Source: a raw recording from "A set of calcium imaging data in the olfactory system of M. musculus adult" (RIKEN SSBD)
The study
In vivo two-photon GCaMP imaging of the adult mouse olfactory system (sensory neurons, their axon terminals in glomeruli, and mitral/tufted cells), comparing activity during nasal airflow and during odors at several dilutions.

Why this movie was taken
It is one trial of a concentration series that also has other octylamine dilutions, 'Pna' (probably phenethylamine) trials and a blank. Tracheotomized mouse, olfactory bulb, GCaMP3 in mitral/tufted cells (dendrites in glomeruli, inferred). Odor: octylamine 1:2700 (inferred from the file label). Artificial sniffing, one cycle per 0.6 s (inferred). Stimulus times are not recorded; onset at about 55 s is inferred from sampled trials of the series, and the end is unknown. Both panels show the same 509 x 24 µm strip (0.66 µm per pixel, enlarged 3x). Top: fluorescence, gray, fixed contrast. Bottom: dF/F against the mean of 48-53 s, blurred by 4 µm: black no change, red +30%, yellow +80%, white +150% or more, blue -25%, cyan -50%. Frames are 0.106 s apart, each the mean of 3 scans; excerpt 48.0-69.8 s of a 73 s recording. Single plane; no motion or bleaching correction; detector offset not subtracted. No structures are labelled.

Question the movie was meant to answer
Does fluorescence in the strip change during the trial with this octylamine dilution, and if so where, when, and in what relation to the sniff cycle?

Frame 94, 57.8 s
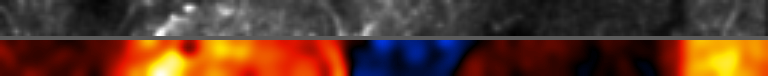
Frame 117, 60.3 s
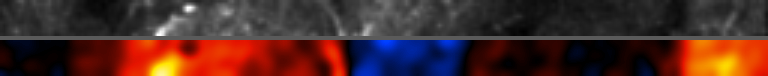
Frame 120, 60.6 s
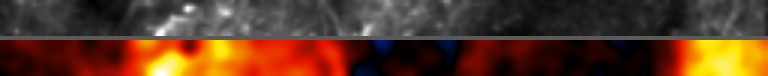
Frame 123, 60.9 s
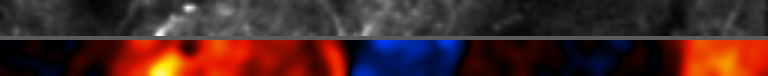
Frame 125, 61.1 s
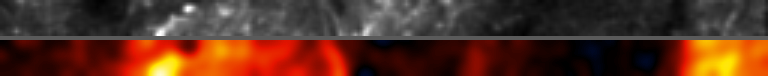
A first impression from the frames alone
Airflow-driven tufts sink below baseline during octylamine although the blank lifts the same tufts. Seen: after an early lift the tufts fall to 8-16% below their pre-odor mean in troughs, with crests of only about 5%, then regain 7-9% crests from 62.3 s. From the notes: in the blank the same tufts stay raised over this period. The true odor-linked deficit may therefore be larger than the negative values alone suggest. Known: lateral inhibition between glomeruli exists in the bulb. Inference: octylamine may suppress mechanically driven output in a neighbouring glomerulus, so odor would turn down the airflow channel instead of adding to it. Different flow or residual odor between single trials could mimic this.

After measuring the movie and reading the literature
Octylamine lowers and retimes an airflow-driven glomerulus
In one trial in one mouse, a spot in the smell centre that pulses with each puff of nasal air did not hold the rise seen without odor when weak octylamine was given, but kept pulsing at about 85% strength and roughly 85 milliseconds earlier in each sniff.

The tests that would settle the cause, repeated blanks, recorded flow and imaging of sensory terminals, cannot be run on this dataset, and each dilution is one trial in one mouse.

The bright tufts pulse with every artificial sniff before any odor arrives. That pulse alone carries them about 11% below and 9% above their mean. The troughs read as suppression during octylamine average -11.4%, against -10.8% before odor. Averaged over whole sniffs, the tufts rise by about 15%, then settle at +1.5% and -2.7% (17, 20). A 3% sag is within the drift among trials. The absolute sinking is therefore mostly the normal sniff trough.

The comparison with the blank holds in 2 of 2 octylamine trials. In the single blank the tufts stay +18% and then +11%; in octylamine 1:2700 the lift collapses within 2-3 s and in 1:100 it is also small (+4.5%, +1.4%). Both phenethylamine trials rise over 40% (20). The blank's lift may itself come from a valve-linked flow change or residual odor, so the word 'suppression' rests on one control.

The airflow pulse is not simply turned down. In 1 of 5 trials, octylamine 1:2700, it keeps about 85% of its amplitude and comes about 51 degrees, or 86 ms, earlier for about 4 s, outside the pre-odor range of -3.5 to +2.4 degrees, and relaxes after odor. The gray panel gives the same value (32). Folding by sniff phase shows a higher early part and a lower peak and late part (24). Spilled light from the bright neighbour would hide this, not create it (24, 32), and averaging three scans barely weakens the rhythm (32).

Three measurements weigh against a local reading. The adjacent neuropil (-48 degrees) and the far left region (-73) shift too, so altered sniff flow in this trial is possible, although the dim gap does not shift. Octylamine 1:100 and phenethylamine 1:2700 show brief early advances. And at 1:100 the sustained shift is missing, with the left neighbour quiet by then while the lift is still absent (32).

My reading, an inference, is that octylamine adds slight early drive and then curtails the response. Whether that arises in sensory neurons or from neighbours is untested. The nearest paper opened found suppression in tufts nearly always with reduced glutamate and little sign of lateral inhibition (PMC8059884). What is left as new is small: the missing lift and early pulse in an airflow-driven glomerulus. The source paper was not readable; its title, phase coding by mechanosensation, suggests that such shifts are its subject.

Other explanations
1. Pure lateral gain suppression of the airflow pulse (first reader): predicts lower amplitude, same phase; in Oca2700 amplitude falls about 15% and phase moves. 10%. For a lateral part: in Oca100 the shift is -28 deg while the left neighbour is at +25% and -8 deg when it falls to +4%, with the right glomerulus steady near +110% (32). Against: Pna2700 shows -19 deg with the left neighbour at only +9%, and Oca100 lacks the lift at 59-61 s with the left neighbour at -2% (32).
2. Receptor or sensory-neuron inhibition: not separable; favoured over lateral inhibition by PMC8059884. About 30% as main source of the negative part.
3. The blank is the odd trial (valve flow, solvent or residual odor): its lift is centred on the region that responds to Pna and ends in an undershoot as Pna does (20), although it also lifts the left glomerulus (24). One blank. 30% for the odor-blank difference; cannot produce the shift inside Oca2700.
4. Changed flow or sniff timing in the Oca2700 trial: several regions shift, so this is stronger than I first judged; against it, the gap does not shift (+7 deg, weak signal) and period stays about 0.60 s (17, 32). 25%.
5. Spill of light from the left glomerulus: it would raise the mean; subtracting 5-50% of it deepens the shift from -51 to between -54 and -86 deg (32); flat across columns (24). 3%.
6. Drift, focus, bleaching: 20% for the -3% sag; it cannot make a phase shift.
7. Frame averaging and display: three-scan averaging attenuates the 0.6 s rhythm by only 5% and equally in all trials (32); the 4 um blur cannot shift time; the excerpt omits 0-48 s, so earlier drift is unseen. Unlikely for (a) or (b).

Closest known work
Nearest opened: PMC8059884, glutamate and calcium imaging of M/T tufts; odor suppression in 7.2% of glomerulus-odor pairs, biphasic in 3.5%; calcium suppression nearly always with reduced glutamate, little evidence for lateral inhibition. Same: suppressive and mixed odor responses in M/T tufts. Left as new, in the passages read: comparison with a blank in a strongly airflow-driven glomerulus, and its phase.
PMC6597857 (opened, 22): artificial inhalation at 0.25 Hz, suppression in 9% of MC and 2% of sTC responses; differs in rate and in having few clean-air responses.
PMC6367436 (opened, 26): strong lateral inhibition from about 5% of light spots; no odor.
PMC7335155 (opened, 21): antagonism in sensory neurons for mixtures; no airflow channel.
PMC7378796 (opened, 25): sniff-locking in OSN and M/T calcium; states that Iwata 2017 found phase advance with faster artificial flow.
PMC3027679 (opened, 31): nasal flow reshapes rat odor responses; supports the flow rival.
PMC3610170 (opened, 30): clean-air sniffing modulates fluorescence across the bulb.
Iwata 2017 and Inagaki 2020: not accessible, known only through citations.

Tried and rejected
First colour decode had a wrong red ramp, clipping near 28%; replaced after reading the ramp (13, 17), so its tuft values are not used. A sniff period of 0.636 s gave a false phase drift in all trials (17); refitted at 0.599 s (20). Troughs as evidence of suppression: rejected, pre-odor troughs match (17). Light spill: rejected (24, 32). My first view that the phase shift was confined to the tufts: rejected, other regions shift too (32). A further dilution could not be opened (14). Searches used up (28).

